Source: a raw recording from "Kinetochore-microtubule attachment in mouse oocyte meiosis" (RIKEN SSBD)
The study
The authors ask how the stability of attachments between kinetochores and spindle microtubules is controlled during meiosis I in mouse oocytes, looking at Aurora B/C kinase, the phosphatase PP2A-B56 and stretching of the paired chromosomes (bivalents).

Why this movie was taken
It is one of a set of oocytes expressing mNeonGreen-Nsl1, PP2A-B56ε-mNeonGreen or PP2A-B56ε-mNeonGreen-Nsl1, apparently to compare PP2A-B56ε fused to the kinetochore protein Nsl1 with the separate fusions. Which one this oocyte had is not recorded. It was not chosen for what it shows and may be uneventful. Left panel: confocal fluorescence, maximum projection of 17 planes 1.5 µm apart; green is the fusion, magenta is H2B-mCherry (chromosomes). Right panel: transmitted light, middle plane only, so the panels cover different depths. Field 30 µm, 0.068 µm per pixel. 60 frames, about 15.1 min apart, 0 to 891.3 min; the stage at the first frame and any treatment times are not recorded. Whole-field jumps are probably microscope re-centring. Images are smoothed, gamma 0.8, with one fixed contrast per channel; a weak channel can be mostly background, and bleaching is uncorrected. Depth is lost in the projection, and events between frames are missed.

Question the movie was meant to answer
How do the chromosomes and the green fusion behave over time in an oocyte expressing one of these fusions?

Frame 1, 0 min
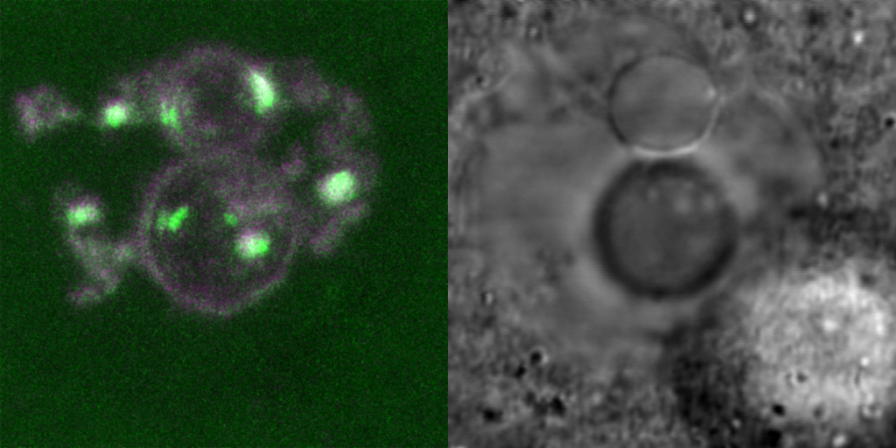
The oocyte is still in prophase I arrest, its nucleus (the germinal vesicle) intact: transmitted light shows smooth nucleoplasm that excludes the granular cytoplasm and holds two round nucleolus-like bodies. H2B-mCherry chromatin forms thin rims around both bodies, with loose strands reaching outward, resembling the "surrounded nucleolus" arrangement of oocytes competent to mature. The fusion is concentrated in a few clumps, most overlapping the densest H2B patches. These are probably chromocentres, where pericentromeric heterochromatin gathers several centromeres, so single kinetochores cannot be counted. This pattern suggests the fusion is already at centromeres and would fit one containing Nsl1, a subunit of the kinetochore's Mis12 complex, but it does not identify the construct.

When mouse oocytes resume meiosis, the nuclear envelope breaks down, 20 bivalents condense and microtubules assemble into a spindle without centrosomes. Kinetochores of homologous chromosomes must attach to opposite poles. Aurora B/C phosphorylates kinetochore proteins and destabilises attachments; PP2A-B56 opposes it, and stretching of correctly pulled bivalents is thought to favour stability. Tethering the phosphatase to Nsl1 would test whether extra phosphatase at kinetochores stabilises attachments, perhaps including wrong ones. No spindle-stage chromosomes are present yet, so this is a pre-attachment baseline.

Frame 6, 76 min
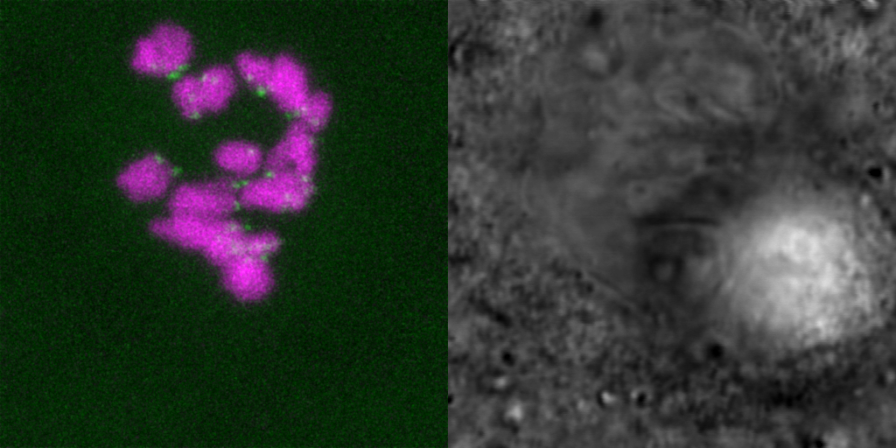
The oocyte has resumed meiosis: between 30 and 45 min the germinal vesicle breaks down, as the round nucleolus-like bodies and the smooth nuclear outline disappear in transmitted light. CDK1–cyclin B is known to drive this step. At 45 min the chromatin is still thin strands, with one ring probably tracing a dissolving nucleolar remnant; by 60 min it has condensed into thick, intensely H2B-labelled bodies. Packing histones into less volume would brighten them, though added H2B-mCherry could contribute.

As the chromocentres come apart, the fusion's clumps resolve into small dots on chromosome edges, some paired, as expected if centromeres separate with their bivalents. This strengthens the case for kinetochore targeting but does not identify the construct, since B56 can also be recruited there. Sharing among many kinetochores could explain the weaker dots; partial release is also possible.

The bivalents remain scattered and partly overlapping, without a metaphase plate. Microtubules are unlabelled, so early spindle assembly is plausible but unseen.

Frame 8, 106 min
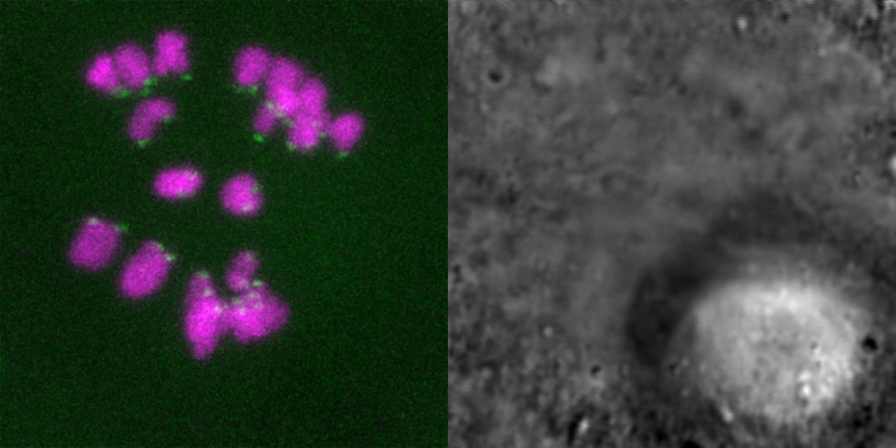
The bivalents are moving outward and turning their centromeres inward, an early prometaphase arrangement. From 76 to 106 min the chromosome group widens from roughly 14 × 19 to 20 × 22 µm and opens into a loose ring with a couple of bivalents across its middle. The fusion's dots sit mostly on the edges facing the interior.

In other mouse oocytes, chromosomes spread over a growing ball of microtubules, arms pushed outward and kinetochores facing in. Growing microtubules and arm-bound kinesins probably act similarly here, though the microtubules are unlabelled.

As they separate, several bivalents show two dots or dot clusters on one side, as in the two at the ring's lower left. Their homologous kinetochores thus do not yet appear pulled toward opposite poles, and the bodies remain compact, without clear stretching. Projection could hide separation in depth. The fusion's persistence at these sites still does not distinguish Nsl1 from B56.

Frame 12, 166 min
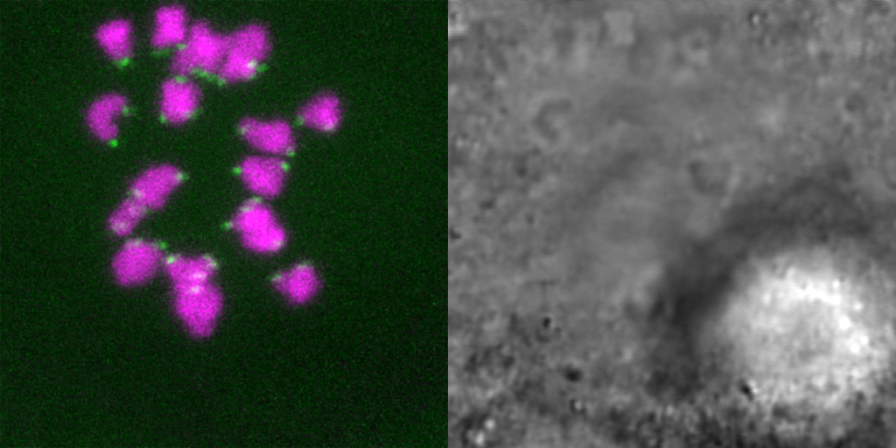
The bivalents are arranging themselves around a hollow centre, probably the surface of the unlabelled microtubule mass, and remain in prometaphase. The two that crossed the middle at 106 min drift together, then part after 136 min and appear to join opposite walls, while the crowded upper-right cluster loosens. By 166 min an elongated ring about 17 × 22 µm surrounds a nearly chromosome-free interior. This resembles the "prometaphase belt" described in mouse oocytes, where chromosomes move along the spindle surface to the rim of the future equator (PMC12457643), though projection hides its three-dimensional form.

Most of the fusion's dots still face inward. They are also gaining fusion: the brightest rise by about half between 121 and 166 min, while H2B rises by less than a tenth, so kinetochores are probably loading it as they mature. A few bivalents now show dots at separate ends or corners, including one on the right wall with dots about 3 µm apart, possibly early attempts at bi-orientation. Rotation could also reveal such pairs: the crescent-shaped bivalent turns its hollow inward while its two dots stay roughly 2.3–2.8 µm apart. Clear, widespread stretching is still absent, so the fusion's effect on attachment stability cannot yet be judged.

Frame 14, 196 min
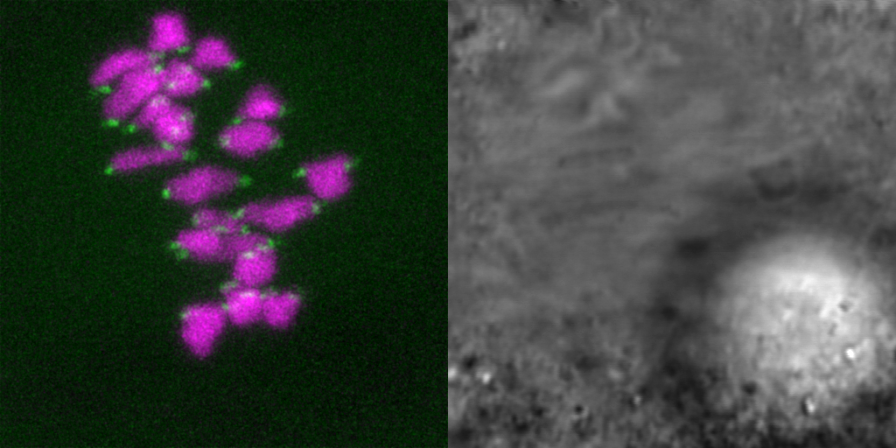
The spindle has probably become bipolar, and many bivalents are now being pulled toward opposite poles. The ring is still open at 181 min, but by 196 min it has collapsed into a slanting band, and several bivalents lie roughly parallel with the fusion's dots at opposite tips. Faint streaks in transmitted light run nearly along the same direction, probably spindle fibres, as in other mouse oocytes.

This is the first clear stretching. The crescent-shaped bivalent, if followed correctly, straightens into a thin bar as its dots separate from about 2.3 to 3.9 to 5.4 µm; two neighbours also reach about 5 µm. Rotation could contribute, but the thinning favours real tension. Sliding along microtubules could stretch them too, so end-on attachment is not proven.

Orientation is incomplete: several bivalents at the lower end keep their dots mainly on one side, and no tight plate exists. Without a matched control, early stretching cannot be credited to tethered phosphatase.

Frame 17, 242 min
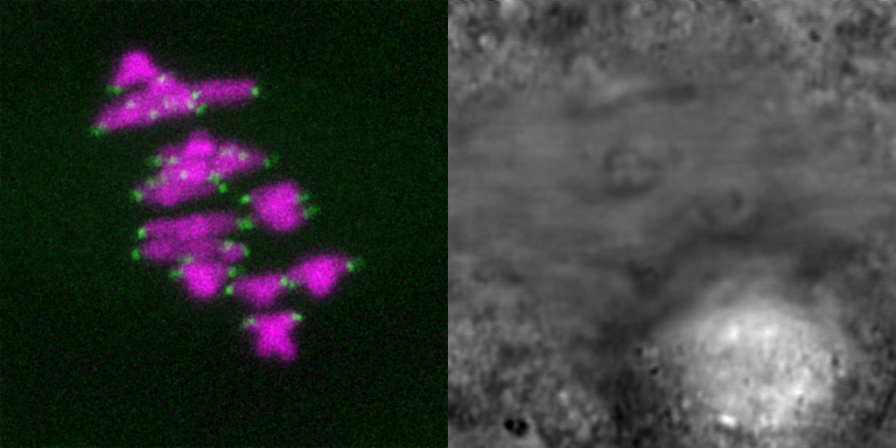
The oocyte is extending bi-orientation to more bivalents, but has not gathered them at the spindle equator. By 211 min the bivalents at the lower end already hold the fusion's dots at two opposite corners. At 242 min the lowest still does, about 3.3 µm apart, with its arms pointing away from the group. This suggests opposite pulls on homologous kinetochores while arms are pushed off the spindle's edge, so the one-sided pattern at 196 min was probably a step toward bi-orientation, or a poor viewing angle.

Tension appears to be sustained: central bivalents lie as thin, nearly parallel bars, with dots up to about 6.8 µm apart, although overlap makes pairing uncertain. Faint spindle-like streaks in transmitted light run along the same direction.

Congression lags: the bivalents regroup within a staggered band still about 21 µm long, with some displaced toward either pole. Kinetochores are therefore probably still adjusting their attachments, and persistent fusion signal alone does not show those attachments are stabilised.

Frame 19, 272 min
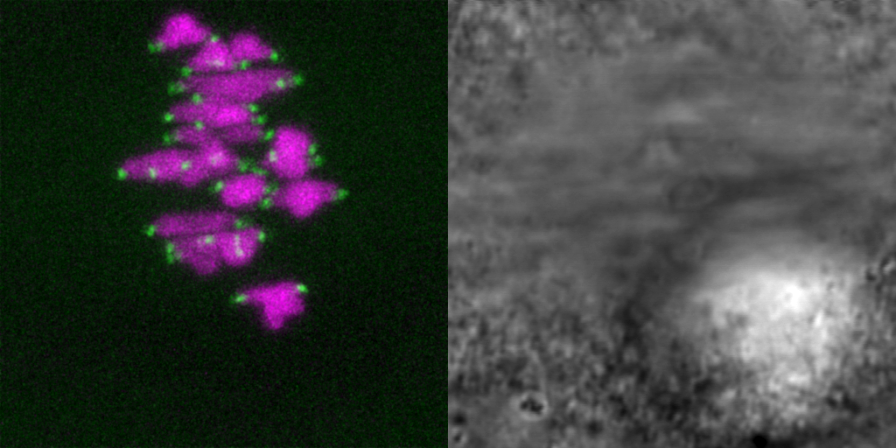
The oocyte is spreading its bivalents across an apparent spindle equator while they remain under tension, but congression is still incomplete. The gap between the uppermost bivalents and the central group closes by 257 min, and by 272 min much of the overlap there has resolved into a stack of nearly parallel bars with the fusion's dots at opposite ends. The belt stays about 21 µm long, and several bivalents remain displaced toward one pole.

Tension may be rising at the spindle's edge: the lowest bivalent's dots separate from about 3.2 to 3.6 to 4.3 µm while its arms still point outward. The uppermost bivalent has the same shape, as expected if kinetochores are held near microtubules while arms are excluded. Rotation could exaggerate the lengthening.

Bi-orientation thus precedes full alignment here, suggesting that opposing poleward pulls are established before they balance. Kinetochores also go on accumulating the fusion: the brightest dots gain about a fifth over this interval and are now about twice as bright as at 121 min, while H2B has not risen. No homologue separation is visible.

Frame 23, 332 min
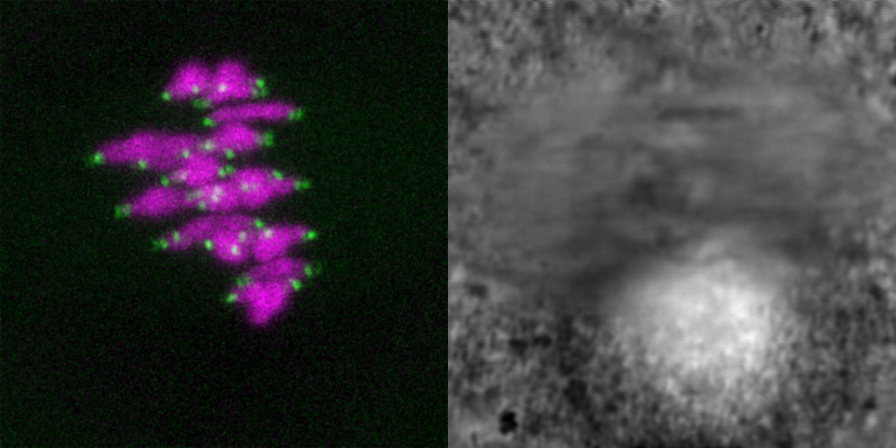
The oocyte brings its bivalents close to alignment, then loses it, so poleward pulls are still not stably balanced. By 287 min the bivalents draw toward the apparent equator, narrowing the group from about 15 to 11 µm along the spindle axis, and the lowest one closes its gap with the rest. They hold this until 302 min, then spread to about 13–14 µm by 317–332 min, with some displaced toward either pole. Spindle tilt could broaden the projection, but the staggered displacements favour movement along the axis, probably through changing microtubule lengths or attachments.

Bi-orientation survives this loss of order. Many bivalents remain parallel bars with the fusion's dots at opposite ends, including a thin one near the top about 6 µm long, so this is not homologue separation. The lowest keeps its dots about 4 µm apart.

Meanwhile the belt shortens across the spindle from about 21 to 18 µm, perhaps as its bivalents pack inward. Poor alignment alone does not reveal altered phosphatase activity.

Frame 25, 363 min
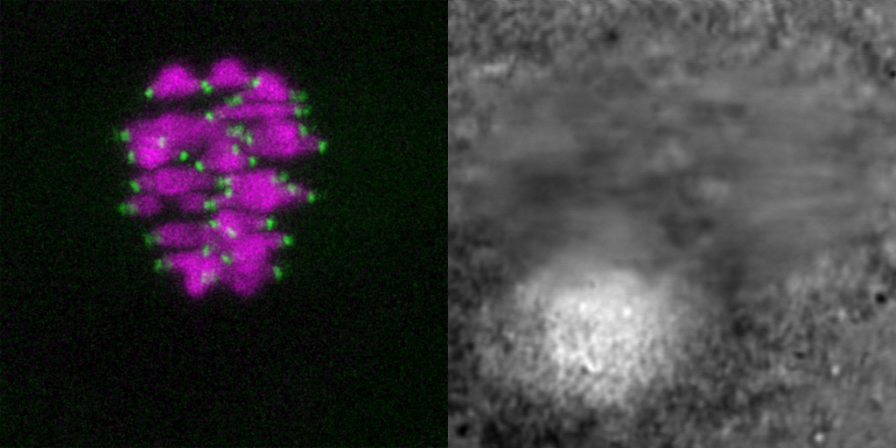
The oocyte keeps most of its bivalents bi-oriented but still does not balance them in a single plate. Instead they sort into two staggered columns either side of the apparent equator, clear by 347 min. The band remains about 13–15 µm wide along the spindle axis, while its tapered lower end becomes blunt, with two bivalents whose arms point outward by 363 min.

This is not general homologue separation: many bodies in both columns carry the fusion's dots at their inner as well as outer ends, as expected for intact, stretched bivalents. One small bivalent differs. At 363 min it appears as two faint H2B-labelled balls with a gap about 1 µm wide between them, dots only at their far ends, about 6 µm apart. H2B in the gap is roughly a quarter to a third of that in the balls, so its homologues may be parting early or joined by a thin chromatin link. A dim link is seen in "hyperstretched" bivalents of aged mouse oocytes, some of which later separate into univalents (PMC4507009), although those stretch beyond 12 µm.

Unequal pulls or shifting microtubule lengths could displace bivalents toward opposite poles. A tilted belt could also project its near and far sides as two columns. Sustained kinetochore signal does not tell whether attachment stability is altered.

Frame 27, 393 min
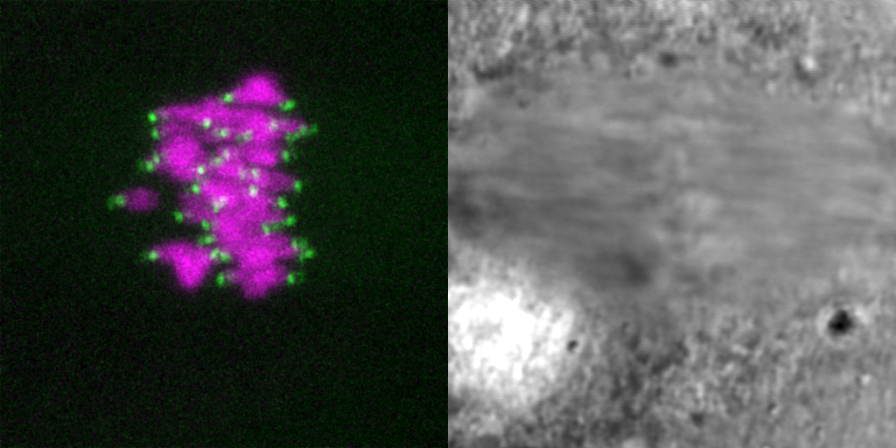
Most of the oocyte's bivalents close up toward the equator again, leaving one small chromosome body behind on the poleward side. By 378 min the two staggered columns have begun to merge, and by 393 min the main group spans about 11 µm along the spindle axis, down from about 13. Such a quick change suggests that the columns were partly unbalanced pulling, though spindle rotation may contribute. Long streaks in transmitted light still run along this axis.

The outlying body is probably the outer half of the small bivalent that had nearly divided at 363 min. It is faintly H2B-labelled and carries the fusion's dots only at its poleward end, with a gap of roughly 1.5–2 µm behind it by 393 min. It moves outward by only about 1 µm relative to the group's centre, so its isolation comes largely from the others closing up. It is probably one homologue that has lost its partner early, perhaps through failed cohesion; in aged mouse oocytes, separation of a bivalent into univalents precedes most segregation errors (PMC4507009). A thin, dim link remains possible, and the partner can no longer be told apart within the group.

General anaphase has not visibly begun: the lagging bivalent below it still holds dots at opposite ends, about 4.4 µm apart. One stray chromosome cannot be attributed to the fusion.

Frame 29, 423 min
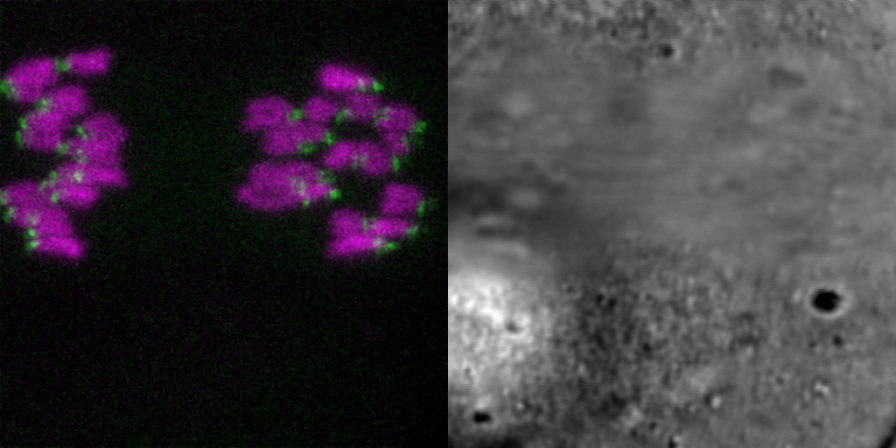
The oocyte has entered anaphase I, sending homologous chromosomes to opposite poles. At 408 min most bivalents remain together and the group is still about 12 µm wide along the spindle axis; by 423 min two sets lie about 7–8 µm apart at their inner edges, one partly outside the field. Anaphase therefore began without a tight plate. This fits reports that a few misaligned bivalents raise too weak a checkpoint response to hold mouse oocytes in meiosis I (PMC3898714).

The fusion's dots now lie mainly poleward of the chromosome arms, unlike the two-ended bivalents before, as expected when kinetochores lead. In mouse oocytes, APC/C activation releases separase, which cleaves arm cohesin, while shugoshin–PP2A protects centromeric cohesin so sisters travel together. Some close dot pairs fit this.

No chromosome or thick bridge is visible between the sets. The stray body holds its outlying place until 408 min, then cannot be followed. Staggered arrival may reflect poor alignment. The fusion's dots dim by about a quarter or more between 408 and 423 min, but H2B dims by a quarter too, so defocus or depth probably accounts for much of it.

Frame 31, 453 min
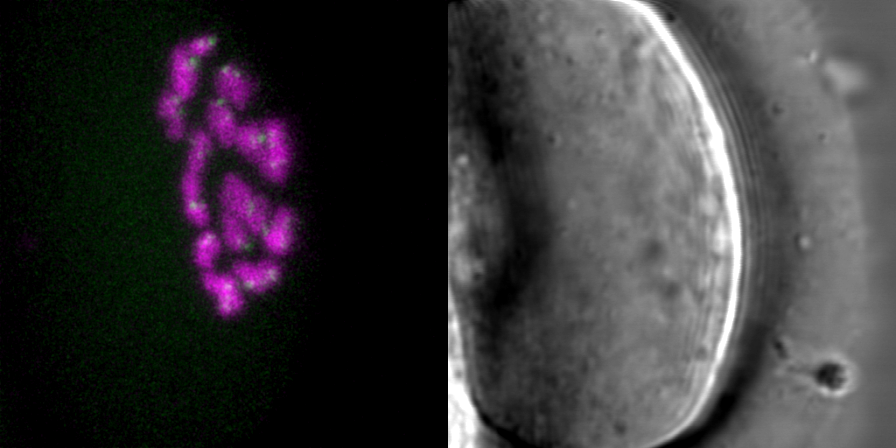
The oocyte is dividing asymmetrically, probably pushing out the first polar body around one set of homologues. By 438 min a boundary separates granular ooplasm from a smoother, domed compartment about 18 µm deep and almost 30 µm tall, which holds this set. By 453 min the compartment abuts a clear layer that is probably the zona pellucida. An actomyosin ring guided by the anaphase spindle is known to drive such cleavage. Most of the other half lies outside the field, so neither relative size nor completed abscission can be judged.

Segregation was quick: at 438 min a trace of H2B at the ooplasm side, probably the sister set, lies about 20 µm away, against 7–8 µm at 423 min.

The extruded set then spreads from about 14 to 19 µm along the outer cortex. The fusion's dots now lie over chromosome bodies rather than consistently leading, perhaps because poleward pulling has relaxed or the set has turned. They are dimmest at 438 min, when H2B has already recovered, so defocus alone does not explain the loss; partial release from kinetochores or a change of orientation could. The compartment also contains diffuse fusion, at least as bright here as in the strip of ooplasm beside it.

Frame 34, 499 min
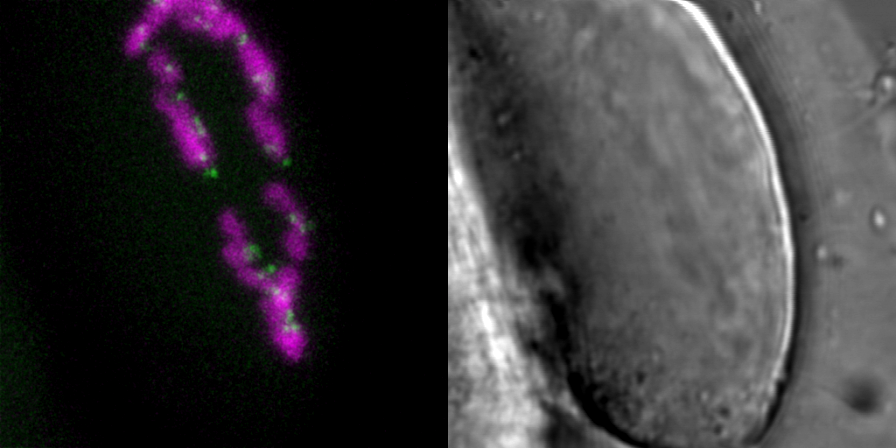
The chromosomes in the probable polar body stay condensed and spread along it instead of rebuilding a nucleus. At 468 min they form an open, curling group about 14 µm across, at least partly because the set turned to show its face. By 483 min they are strung out in a loop about 24 µm long, which then extends beyond the field. Rotation alone is unlikely to explain that length.

Chromosomes lining a nearly empty interior, several with the fusion's dots facing inward, resemble the meiosis I belt. Unlabelled microtubules may therefore be reorganising them; in other oocytes, polar body chromosomes can also interact with microtubules. Spreading within the elongated compartment is an alternative, and no second division is visible.

The fusion remains on kinetochores: close dot pairs, probably sisters, and dots protruding past chromosome ends are clear at 499 min. Their brightness has partly recovered from the low at 438 min while H2B has not brightened, so any loss at anaphase was temporary, through reloading or a better viewing angle. Diffuse fusion in the compartment has weakened since 453 min.

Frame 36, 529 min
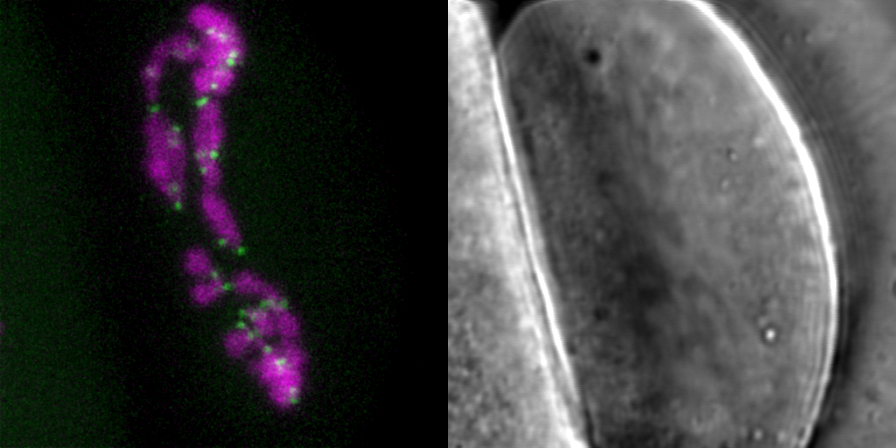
The chromosomes in the probable polar body remain condensed, and their open loop is folding into a narrow band with a compact cluster at its lower end. The loop keeps its shape until 514 min, about 26 µm long. By 529 min its upper walls have closed from roughly 6 to 3 µm apart with little change in length. Unlabelled microtubules may be drawing them together, but a turning loop could look the same. In the lower cluster, several of the fusion's dots gather between the chromosomes, like kinetochores facing a small microtubule focus. Close dot pairs persist and no two sets part, so nothing indicates sister separation.

Cytokinesis looks well advanced: by 529 min the ragged border with the ooplasm has become a sharp double line, probably two apposed membranes, although a focus change could sharpen it. Abscission remains unproven. The compartment measures about 20 µm deep and nearly 30 µm tall, within the usual range if the whole oocyte, which is not in view, is of normal size: control mouse polar bodies are about 41–43% as wide as the oocyte (PMC7341875). The ooplasm now shows more diffuse fusion signal than the polar body, the reverse of 438 min, hinting at unequal retention of unbound protein or differing depth.

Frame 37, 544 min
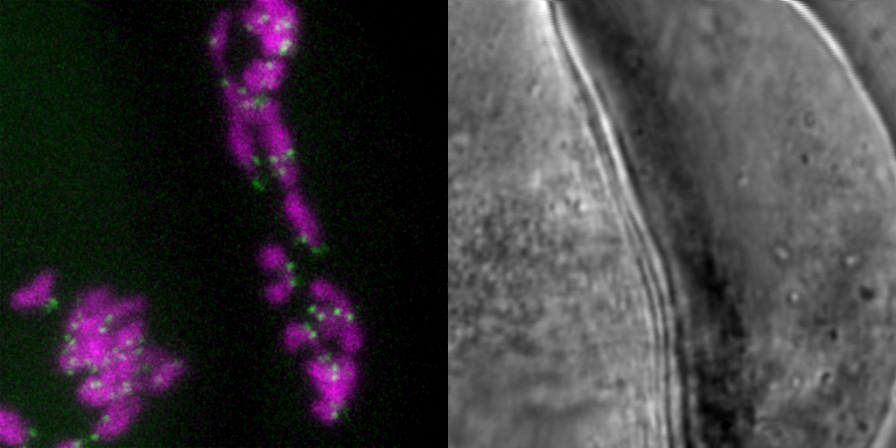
The oocyte now has a condensed chromosome set on each side of the division boundary, which confirms that the homologues were shared between ooplasm and probable polar body. As the field shifts, the ooplasm set comes into view: a clump about 8 × 10 µm, close to the new boundary, with outlying chromosomes beside it. No nucleus is visible around it, as expected in mouse oocytes, which pass into meiosis II without rebuilding one.

The fusion sits on this set too, as small dots, some in close pairs that are probably sister kinetochores. At least two outliers carry dots on the side facing the clump, arms outward, so unlabelled microtubules may already be gathering them into a second spindle. They could also have lagged in anaphase.

In the polar body, the loop's walls continue to close and now partly touch, though rotation remains possible. Its lower cluster and dots are otherwise unchanged. The ooplasm's stronger diffuse fusion signal persists.

